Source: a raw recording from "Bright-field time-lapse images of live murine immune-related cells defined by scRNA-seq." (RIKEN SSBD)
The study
Single live mouse cells were filmed in bright field, then isolated by an automated cell picker and profiled by single-cell RNA sequencing, which gave each cell its type. One set covers three cell lines (T cell, leukemia, hematopoietic progenitor), apparently imaged as a mixture (inferred from the file name); another covers primary blood cells.

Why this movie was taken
It is one of many recordings in a collection pairing each cell's label-free images with its sequencing-defined type. This cell was assigned to the T cell line. No treatment, stimulus or control is recorded; medium, temperature and substrate are unknown. Greyscale transmitted light, Nikon Ti2-E, 20x objective, one focal plane; there is no reporter, and brightness is optical contrast that depends on focus. 30 frames, 1 min apart, 0 to 29 min. The field is a 32 x 32 µm crop, enlarged 4x from 100 x 100 pixels (0.08 µm per pixel as shown), so fine detail is interpolated. Contrast is fixed; no frames were dropped or averaged. The crop appears re-centred on the cell in each frame (inferred), so travel across the dish cannot be read.

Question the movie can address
What do this cell's outline, shape and internal bright-field texture look like over 29 min, and do they change?

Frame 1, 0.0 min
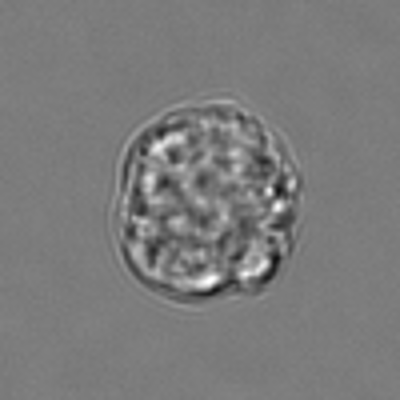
This is a single mouse cell, assigned to a cultured T cell line by its later RNA profile. In lymphocytes generally, a large nucleus fills most of the cell, with a thin layer of cytoplasm carrying mitochondria, vesicles and lipid droplets. Beneath the plasma membrane, a cortex of actin and myosin sets surface tension. Where that cortex weakens or detaches, internal pressure can push out a bleb; where actin polymerises locally, the membrane ruffles or protrudes. With no stimulus recorded, the movie probes how the cell's shape and interior behave over half an hour, on its own.

At the start the cell is compact and nearly round, about 15 to 16 µm across, large enough for a growing, cycling lymphoid cell rather than a small resting one. It has no long protrusion or obvious uropod, so it is not clearly polarised for migration. Its surface is uneven, though: one flank carries a rounded lobe set off by a cleft, with a few compact refractile granules nearby, probably vesicles or lipid droplets. The lobe could be a bleb, a ruffle or a small attached body; one frame cannot decide. The continuous border suggests an intact membrane, while the mottled interior hides any clear nuclear boundary.

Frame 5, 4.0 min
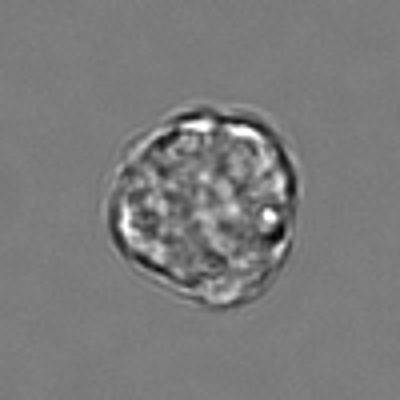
The cell is remodelling its surface within minutes, without a net change in size (still about 15 to 16 µm across). The original lobe broadens by 1 min and merges into a wide bulge by 2 min, as another swells on the opposite flank. That flank becomes a blunt, granular protrusion at 3 min and is largely drawn back by 4 min, leaving a rounder cell with one low bulge. This weakens the idea of a small attached body.

Two mechanisms could explain this. Local cortical weakening, pressure-driven bulging and actomyosin retraction would make blebs; in general a bleb expands quickly and retracts over 1 to 2 min (PMC4632591). In mouse primary T cells, however, blebs appeared only when the actin nucleator Arp2/3 was reduced, and unmanipulated cells made actin-driven lamellipodia instead (PMC7028084), so ruffling is at least as plausible in a healthy T-line cell. One-minute sampling would miss much of either process. No flank stays in front, so there is no sign of stable polarity.

The internal texture also rearranges almost completely each minute; organelle movement may contribute, but rolling of a loosely attached cell or focus shifts could do the same, and rolling could also carry bulges around the outline.

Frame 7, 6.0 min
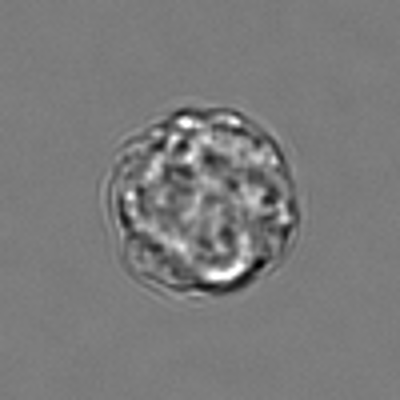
The cortex keeps yielding at one place while pulling in at another, and the cell now carries several small bulges at once instead of one broad one. By 5 min a blunt lobe about 2 to 3 µm wide pushes out beside the site where the refractile granule sat, with a sharp cleft at its base. By 6 min it has flattened to a slight point, so it lasted no more than about two minutes. Meanwhile a paler margin widens on the opposite flank, and by 6 min a new shallow bulge lies next to it, set off from the main body by an inner contour.

This turnover fits blebbing, with the inner contour perhaps marking the old cortex or simply the edge of an overlapping fold. The newest bulge looks granular; young blebs in other cells are usually organelle-poor, so a cytoplasm-filled bulge or ruffle is also plausible. The cell stays about 15 µm across, with no lasting front.

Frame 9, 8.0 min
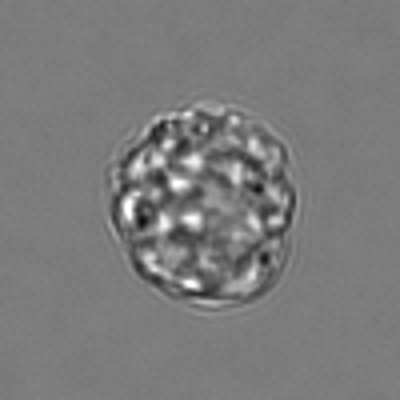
The cortex smooths one side of the cell while the other stays lobed, then small lobes spread around more of the outline. By 7 min the granular bulge and its inner contour have merged into a smooth, continuous arc, so that boundary lasted only about a minute. This fits a re-formed cortex or an unfolded overlap equally well. Meanwhile, a broad lobe ends in a sharp cleft on an adjacent flank. By 8 min that flank carries several shallow lobes about 1 to 3 µm wide, as if the cortex were yielding at scattered weak points rather than at one front.

The cell remains about 15 by 16 µm, so the membrane is being redistributed without obvious swelling or shrinkage. A ring-like body about 1.5 µm across, possibly a vacuole or a small fold, appears beside the cleft at 7 min but cannot be followed. The interior's coarser bright patches at 8 min could be vesicles or droplets, though a focus shift or cell rolling could produce them too.

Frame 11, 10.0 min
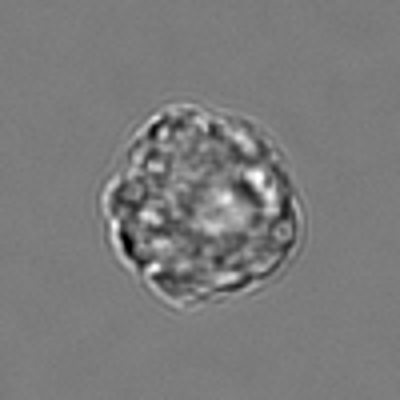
The cortex gives way over a wider area, and the cell pushes out one of its largest bulges so far. By 9 min a lobe about 6 µm across rises 2 to 3 µm from a flank that was only finely lobed at 8 min, with a dark band at its base. By 10 min it has subsided into a narrower dome, while a small lobe stands on the adjacent flank and a blunt, pointed bulge with a sharp cleft sits roughly opposite. Such quick turnover still fits pressure-driven bulging followed by actomyosin retraction. The lobe is already granular at 9 min, so either cytoplasm flowed in within a minute or this is a thick, actin-driven ruffle. Rolling could move it out of view.

The cell stays about 15 to 16 µm across, without a lasting front. Its centre is now finer-textured, with coarse patches mostly near the edge, perhaps a focal plane through the nucleus. A ring-like body about 1.5 µm wide lies near the border, possibly a vacuole, but cannot be linked to the one at 7 min.

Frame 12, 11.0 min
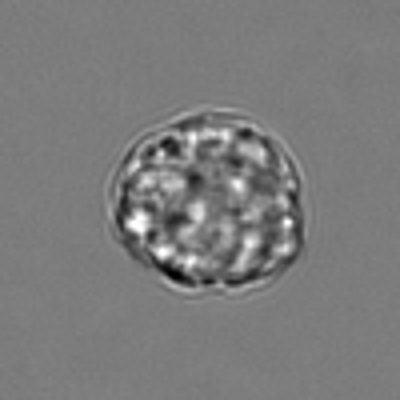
The cell draws in its most prominent projections within a minute: the pointed bulge, its sharp cleft and the small lobe on the adjacent flank all disappear by 11 min. It becomes smoother in outline, about 15 by 16 µm, with only a slight loss of length. Actomyosin contraction probably restored a more even cortex, although rolling could have turned the bulges out of profile.

The surface has not become uniform, however, because shallow notches remain. A low, smooth, pale margin about 1 µm deep lies over one side and a thinner crescent borders another flank. Such margins can be young blebs, where membrane lifts away before organelles follow. Here, though, the pale line and the dark line inside it are only about 0.7 µm apart, like the plain edge of other cells in this dataset that are slightly out of focus, so lifted membrane is not shown.

Coarse patches now cross the centre as well, so the finer texture at 10 min was not a stable view of the nucleus. The ring-like body cannot be followed.

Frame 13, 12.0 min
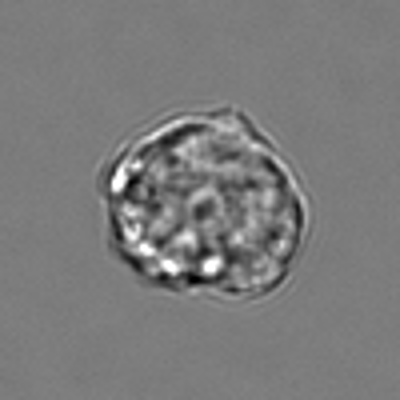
The surface loses its brief smoothness by 12 min as it yields at two separate sites. A low, angular peak with one straight flank stands on the side that carried the pale margin at 11 min. A rounded bulge about 4 to 5 µm wide, filled with fine granules, now stands out beside the shallow notch already present at 11 min. The bulge fits pressure pushing cytoplasm through a weak stretch of cortex, while the peak looks more like a ruffle, fold or tethered membrane than a simple round bleb. The cell is now slightly oval, about 17 by 15 µm, so any change in overall size is slight.

Coarse, refractile granules again line the flank next to the notch. The notch's persistence favours some local remodelling over a large roll this minute, but the interior otherwise keeps almost no resemblance to 11 min, so rolling is not excluded. The centre is finer-textured, consistent with an off-centre nucleus displacing organelles to one side. A ring-like feature about 2.5 µm wide there could be a nucleolus, vacuole or focus effect.

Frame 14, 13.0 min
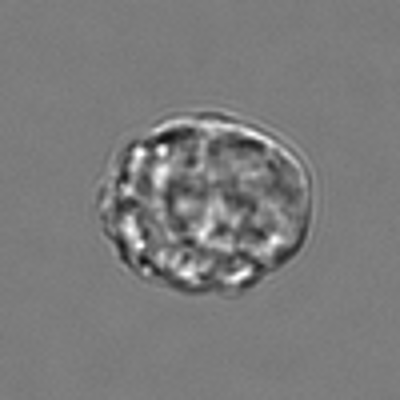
The cell smooths one side while fine irregularities break out on the other, and its whole body lengthens. By 13 min the angular peak has flattened into a long, even arc, and the granular bulge has been drawn in, leaving a nearly straight flank. Such quick loss fits renewed cortical tension, and suggests the peak was a transient fold or ruffle rather than a fixed tether. The cell is now distinctly oval, about 17 by 14.5 µm, along nearly the same axis as at 12 min, with no clear change in projected area.

Opposite the smooth arc, a pale fringe about 1 µm deep stands outside the dark cell edge. It could be a small bleb or thin ruffle, but an edge slightly out of focus gives the same pair of lines.

Coarse refractile granules stay on the same side as at 12 min, although their arrangement changes. That fits an off-centre nucleus crowding organelles to one side, but the rest of the interior cannot be matched, so it is weak evidence against a roll. The central ring-like feature is gone, so a focus effect or transient overlap is likelier than a stable nucleolus.

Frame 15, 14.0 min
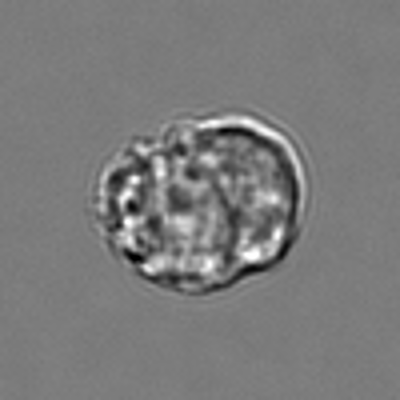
The cell keeps its two-sided pattern, with fine lobes spreading along one side while the opposite side swells into a smooth, broad dome. By 14 min part of the long, even arc has broken into at least two small lobes, each about 1 to 2 µm wide, extending the uneven surface beyond the fringe seen at 13 min. The fringe itself now blends into a rounded margin. The nearly straight flank has become a shallow concavity at the base of the dome. Bulging at scattered weak points, with tension holding in the surface between them, would explain this, though small ruffles remain possible. The cell is about 17 by 14 µm, one of its most elongated shapes so far, and its projected area does not rise, so it changes shape without clear swelling.

The long axis stays within about 15 degrees of its direction at 13 min, so the body did not turn far in the plane of the dish. Coarse granules stay mostly on the lobed side, but the interior otherwise cannot be matched, so rolling about the long axis is not excluded. A dark curved line, about 5 to 7 µm long, now runs inward from near the concavity. It may be a surface fold, the bulge's base or part of the nuclear edge; an indentation on only one side does not establish division.

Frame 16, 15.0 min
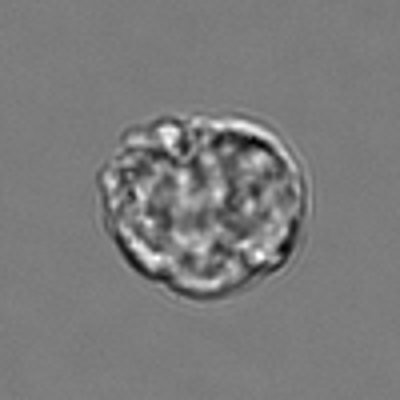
The cortex keeps yielding along the same side, where the faint lobes of 14 min have become distinct by 15 min. One is a compact, refractile knob about 2 µm wide with a cleft beside it. Its neighbour is a flatter, paler lobe, separated from the cell body by a dark inner contour. The persistence of this lobed side beside the smooth arc suggests a regional difference in the cortex, perhaps weaker membrane attachment or more active actin. The pale lobe fits a bleb lifting off the old cortex, though an overlapping ruffle would look similar.

Opposite, a shallow bulge about 7 µm wide now lies between two notches, one near the earlier concavity, so the broad dome is less distinct. The cell remains about 16 to 17 by 14 to 15 µm, without clear swelling.

The dark inward line is no longer continuous, making a transient fold or focus effect likelier than a division furrow. Coarse granules also no longer cluster strongly on the lobed side, which weakens the case for a stably off-centre nucleus.

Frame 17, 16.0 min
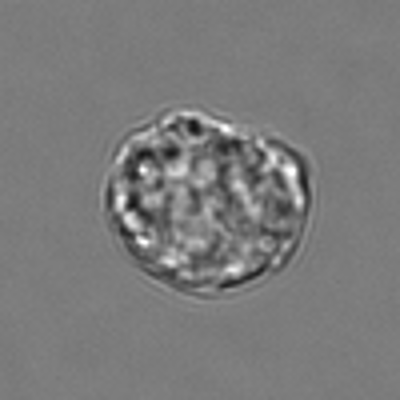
The cell redraws its small lobes by 16 min while keeping its overall shape: the lobed side smooths and the formerly smooth arc becomes uneven, but the body remains oval along nearly the same axis as in the previous minutes. The refractile knob and its cleft are gone, and the pale lobe has lost its separate outline. A low, blunt peak about 6 µm wide now stands near that site, perhaps because the small lobes merged or were drawn in as membrane folded up beside them. Next to it, the old arc has flattened into a slope ending at a notch, beyond which a bulge about 5 µm wide rises. On the opposite side, the shallow bulge and its notches have become an even curve with a thin dark edge.

The swap of lobed and smooth stretches weakens the 15 min idea of a lasting regional difference in the cortex, and shifting weak points or ruffles would explain it. The interior rearranges too, but the steady long axis argues against a large turn in the plane of the dish. The cell stays about 17 by 14.5 µm, without clear swelling.

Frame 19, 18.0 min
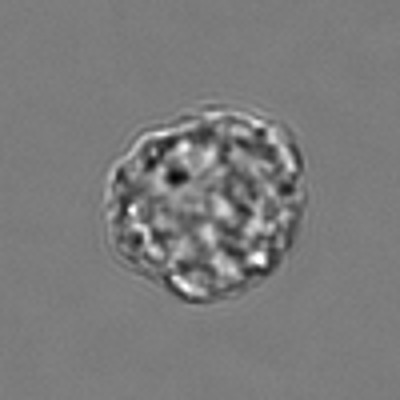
The cell keeps shifting where its surface yields, and neither site bulging at 16 min stays distinct. By 17 min the blunt peak has blended into a broad dome and its neighbouring notch has filled out, while a rounded lobe about 3 to 4 µm wide, with a cleft at its base, stands out on an adjacent flank. By 18 min that lobe is gone. The side that held the peak is now a long, shallow slope, and a low lobe with a notch beside it appears roughly opposite. This turnover again fits brief bulging and retraction or short-lived ruffles, though partial rolling could contribute.

At 17 min granules bead around the border and part of the interior is finer-textured, as if the focal plane crossed the nucleus. By 18 min coarse patches cover the centre again, so this was no lasting rearrangement. A dark body nearly 2 µm wide could be a droplet or vacuole, but cannot be matched securely to a smaller one at 17 min. The outline shortens from about 17.5 by 14.5 µm to 16.5 by 14.5 µm as the lobe is lost, so the cell stays oval, without clear swelling or a lasting front.

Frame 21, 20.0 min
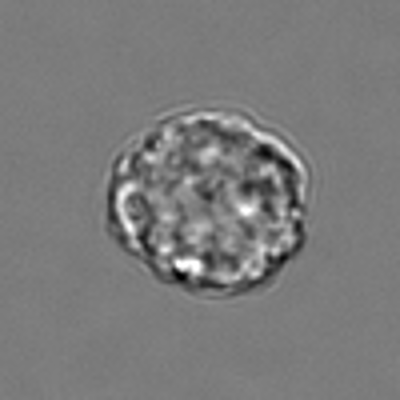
The cell trades one set of small surface features for another, without swelling. By 19 min the long slope has given way to a broad dome with a step at its base, while the low lobe of 18 min has flattened into an even edge lined by refractile granules. Just past that row, a tiny pointed projection about 1 to 2 µm wide and 1 µm tall stands out, more like an actin-supported or tethered point than a round bleb; it is gone by 20 min. A pale, granule-poor lobe about 1 µm deep also appears on an adjoining flank.

By 20 min a bright arc about 4 µm long runs just inside the dark edge of that flank, with an oval region about 2 by 3 µm inside it, perhaps a vacuole or a fold. The bright arc lies only about 0.8 µm from the dark edge, so it may be simple edge contrast rather than an old cortex under lifted membrane. The dome's step has gone, and a shallow, smooth bulge about 6 µm long rises on another flank.

The row of granules is replaced by one bright patch about 2 µm wide, perhaps clustered vesicles or droplets, though a partial roll or focus shift could overlap them. The dark body of 18 min cannot be followed. The cell is still oval, about 17 by 14.5 µm, with its long axis near where it lay from 12 min on, but with no lasting front.

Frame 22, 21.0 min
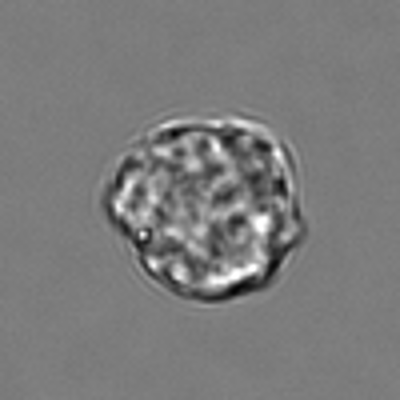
The cell pulls in its broad bulges and leaves two small, angular projections on roughly opposite flanks by 21 min. One is a pointed lobe about 2 µm wide, with a dark edge at its base, near the end of the 20 min smooth bulge, which has itself flattened. The other is a blunt corner beside the place where the bright arc lay. Renewed cortical tension probably drew the membrane in, while local folds, ruffles or tethered patches held the points out. Their angular shape fits a simple pressure-driven bleb less well.

Another side is a broad, gently curved edge with a pale rim over a dark line about 6 to 7 µm long. The two lines are mostly about 0.8 µm apart, as at an ordinary cell edge slightly out of focus, and the outline does not bulge there, so it is not evidence of lifted membrane. The bright arc has broken up and its oval region is no longer distinct, so a transient fold now seems likelier than a lasting vacuole.

A refractile granule about 1 µm wide, possibly a lipid droplet, now stands out beside the blunt corner, though focus could have revealed it. The cell stays about 16.5 by 15 µm, without clear swelling.

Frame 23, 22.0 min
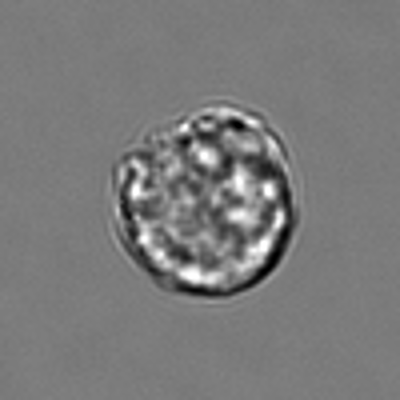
The cell draws in both angular projections by 22 min, leaving much of the outline as one smooth, continuous arc. Their loss within a minute fits renewed actomyosin tension and argues against fixed tethers, although rolling could have turned them out of profile.

The surface now yields on the side that was broadly curved at 21 min. There a granule-containing dome about 7 to 8 µm wide stands out, so cytoplasm may have pushed out here, or an overlapping fold may have opened. Beside the dome lies a shallow, finely beaded recess about 4 µm wide, and beyond it a small lobe with a hooked inner contour, perhaps a ruffle or folded membrane. The recess has a faint border, which may be thin or out-of-focus membrane rather than a rupture.

A bright, patchy band lines the inside of the smooth arc. It could be vesicles or droplets, but it follows a strongly dark edge and may be edge contrast as much as organelles. The distinct granule of 21 min cannot be followed. The cell is about 16 by 14.5 µm, without clear swelling.

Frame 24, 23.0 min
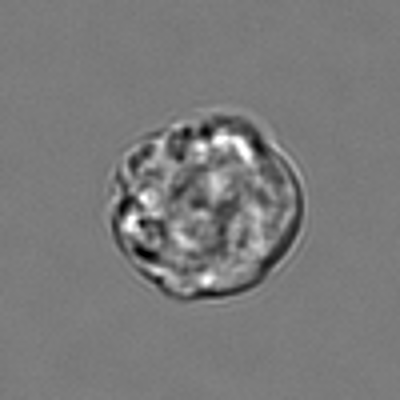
The cell lets its surface out again by 23 min, filling the recess and breaking the smooth arc into several shallow bulges. The beaded recess now lies under a continuous, gently sloping edge, which supports the reading of thin or out-of-focus membrane rather than a rupture. Oval dark bodies about 1 to 2 µm long sit just beneath it, perhaps vacuoles or spaces between membrane folds. The hooked contour is gone, so it was probably a transient fold.

On the flank beyond the dome, a broad, low bulge about 10 µm long swells between a step at the dome's base and another at its far end. Its interior is finely textured, which would fit cytoplasm entering with few large organelles. The bright band that lined this arc at 22 min is missing, but a change in edge focus could remove it. The dome itself is narrower, and small notches mark the opposite side.

The centre is also finer-textured, perhaps a focal plane through the nucleus, though rolling could rearrange both interior and outline. The cell is about 15 to 16 µm across, without clear swelling.

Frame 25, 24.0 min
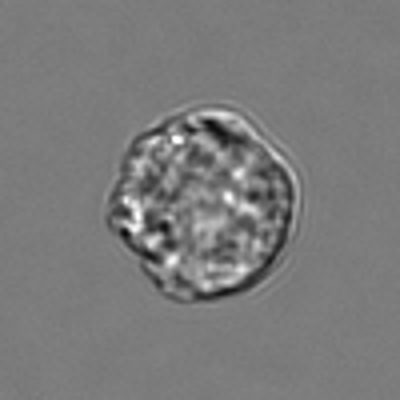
The cell pulls the long, low bulge back into an even arc by 24 min, removing the steps at both of its ends, while the surface yields at smaller sites elsewhere. The former bulge region now holds coarse bright and dark granules close to the edge, so organelles may have moved into cytoplasm that was fine-textured at 23 min, although rolling or a focus shift could also bring them into view.

Where the granular dome stood, a pale rim lies above a dark inner band some 4 µm long. The band sits about 1.3 to 1.5 µm inside the rim, somewhat deeper than the roughly 0.9 to 1 µm typical of a plain edge in other cells of this dataset. A thin fold or lifted membrane is therefore possible but not established. The same side has shown a pale rim over a dark line in many earlier minutes, with and without a bulge, so this contrast alone does not mark a bleb.

On the opposite side, a small, blunt point about 2 µm wide with a bright curved inner edge projects near a sharp notch, perhaps a ruffle or fold. The oval dark bodies are no longer distinct, making transient spaces between folds likelier than lasting vacuoles. The cell remains about 15 by 16 µm, without clear swelling.

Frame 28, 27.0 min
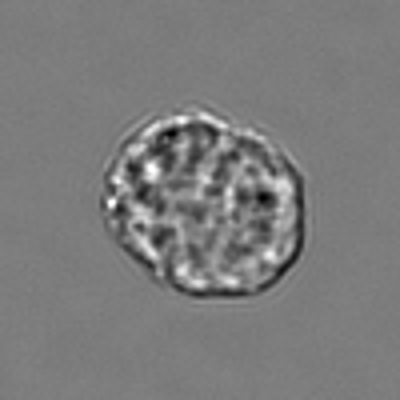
The cell pushes out and draws back a pair of domes slowly enough to follow. By 25 min two neighbouring domes parted by a notch stand where the pale-rimmed edge was, and a beaded, granular lobe fills out beside them. By 26 min the domes are about 6 µm wide, the notch is sharper with a bright line running inward, and mottled texture replaces much of the dark bands beneath their rims. By 27 min the notch is shallow, the granular lobe has merged into the outline, and the opposite side has flattened into straight facets. The cleft's retreat makes a division furrow unlikely.

Blebs of mouse T cells in another study expanded in about 19 s, retracted in about 32 s and were roughly 3 µm wide (PMC7028084). These domes are wider and outlast two frames, so broad ruffles, folds or merging bulges fit at least as well as a single bleb. The mottling could be cytoplasm entering the domes, but it could equally be a change of focus, since pale rims persist at both times.

A dark body about 1 µm wide, perhaps a vacuole or droplet, stays within about 1.5 µm of one place from 24 to 27 min. With the notch also holding position, and the interior partly recognisable from 26 to 27 min, this favours genuine remodelling over a large roll here. The cell is about 16 to 17 by 14.5 µm.

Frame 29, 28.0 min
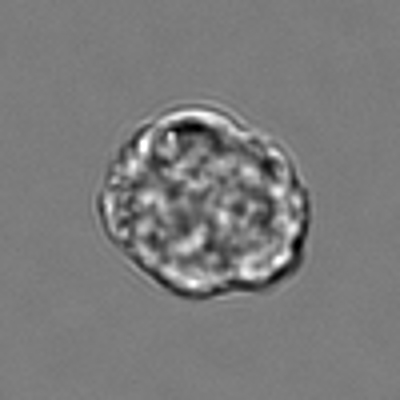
The cell changes its surface in patches by 28 min while keeping its overall outline from 27 min. The straight facets become lobed: a shallow indentation now separates two low bulges, and a blunt corner and another small lobe stand out farther along that side. The neighbouring flank, which had a small step, is drawn into an even slope, so yielding and pulling-in still occur side by side.

One of the two earlier domes rises again in the outline, with a pale rim above a dark band some 4 µm long. The rim and band are about 1.1 µm apart, close to an ordinary edge, so the dome is real but membrane lifting off the cortex is not shown. Its return at or near the same place, with the shallow notch beside it roughly persisting, argues against a large roll. Another flank carries a low lobe filled with fine beads, perhaps small vesicles or a ruffled surface.

The dark body followed since 24 min can no longer be matched securely. The cell is about 17.5 by 15 µm, and its projected area is about 8% above its average, the largest so far. In a single frame this probably reflects lobes spreading into profile rather than a gain in volume.

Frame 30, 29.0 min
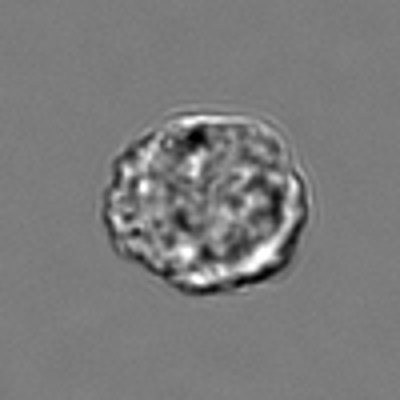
The cell pulls in its larger bulges by 29 min, leaving finer irregularities on one flank. The dome flattens and the notch beside it fills out, and the dark band under its rim shrinks to a compact spot about 1 to 1.5 µm wide, as if the edge settled or an overlap opened. On the opposite side, the indentation between the two low bulges nearly disappears. A bright band roughly 10 µm long runs just inside the dark edge there; a cleared cytoplasmic rim or a fold is possible, but edge contrast would look the same. The beaded flank and its once-even neighbouring slope become finely scalloped, so retraction may have crumpled spare membrane into small folds or ruffles. Partial rolling could contribute.

The cell is about 17 by 15 µm, its projected area back near average after the 28 min peak. Across 29 min, this T-line cell keeps an apparently continuous border while its small lobes and texture change nearly every minute, with no lasting front or division. Its oval outline is steadier, holding nearly one long axis from 12 to 20 min and again from 25 to 29 min. Blebs, actin ruffles and folds all remain possible causes of the lobes, and bright field cannot identify their molecular drivers.

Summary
This single cell, assigned to a mouse T cell line, keeps remodelling its surface for 29 min while staying compact, about 14 to 17.5 µm across. In other cells, actomyosin tension under the membrane resists internal pressure; blebs form where the cortex weakens or detaches, and retract as it re-forms. That cycle may explain some bulges here, but actin ruffles and folds fit at least as well, and rolling remains possible.

At 0 min one flank carries a cleft lobe, gone as a separate lobe by 2 min. Bulges then come and go around the outline, including a lobe about 6 µm wide at 9 min. The cell loses its projections at 11 min, then becomes oval and holds nearly one long axis from 12 to 20 min. Within that oval, one side is smooth and the other lobed at 13 to 15 min, and the small lobes are redrawn at 16 min. At 22 min a smooth arc faces a dome and a beaded recess. Two neighbouring domes can be followed from 25 to 27 min, projected area peaks briefly at 28 min, and one flank is finely scalloped at 29 min. No lasting front, division or rupture appears.

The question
The movie answers partly. Outline and shape are clear: the cell is nearly round to oval, with a continuous-looking border and shallow lobes and notches that change nearly every minute (compare 0, 11, 16, 22 and 29 min). Projected area varies by only about 3% around its mean, apart from a one-frame rise of about 8% at 28 min, and one focal plane cannot give volume.

Pale rims over dark bands are not reliable signs of lifted membrane. Similar line pairs, about 0.9 to 1 µm apart, ring whole cells elsewhere in this dataset, and transparent objects switch between bright and dark as focus changes (PMC3928359). In this cell they keep mostly to one side from 9 min on.

The internal texture is mottled, with refractile granules and no stable nuclear boundary. It is nearly unrecognisable from one minute to the next, and turning the image in its plane does not restore the match. Organelle movement, rolling out of the plane and focus shifts look alike. Re-centring hides migration. Two other T-line cells checked were smaller and smoother in outline, but further from focus, and a third was round with visibly moving droplets, so lobes this marked are not shared by all T-line cells.

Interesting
1. Shape changes on two time scales. Small lobes lose most of their resemblance within one to two minutes, while the oval outline keeps nearly the same long axis from 12 to 20 min and again from 25 to 29 min. A slower body-scale tension or adhesion pattern may sit beneath fast local remodelling. Confidence is moderate for the shape and low for the cause. Volumetric imaging of F-actin and myosin in cells on adhesive and non-adhesive surfaces would test it.

2. The lobes look slow and broad for T-cell blebs. In mouse primary T cells, blebs appeared only when Arp2/3 was reduced, expanded in about 19 s, retracted in about 32 s and were about 3 µm wide (PMC7028084). Here a lobe reaches about 6 µm, and the domes of 25 to 27 min outlast two frames. Actin ruffles or merged bulges could explain this. Confidence is low, because one-minute sampling can join separate events. Imaging every second with an Arp2/3 inhibitor, or with para-nitroblebbistatin against myosin II, would separate them.

3. Retraction may crumple spare membrane. As larger bulges shrink between 28 and 29 min, one flank becomes finely scalloped, suggesting membrane is stored in folds. Confidence is low, from one interval. Three-dimensional membrane imaging could measure area during retraction, and mild osmotic swelling should smooth true folds.

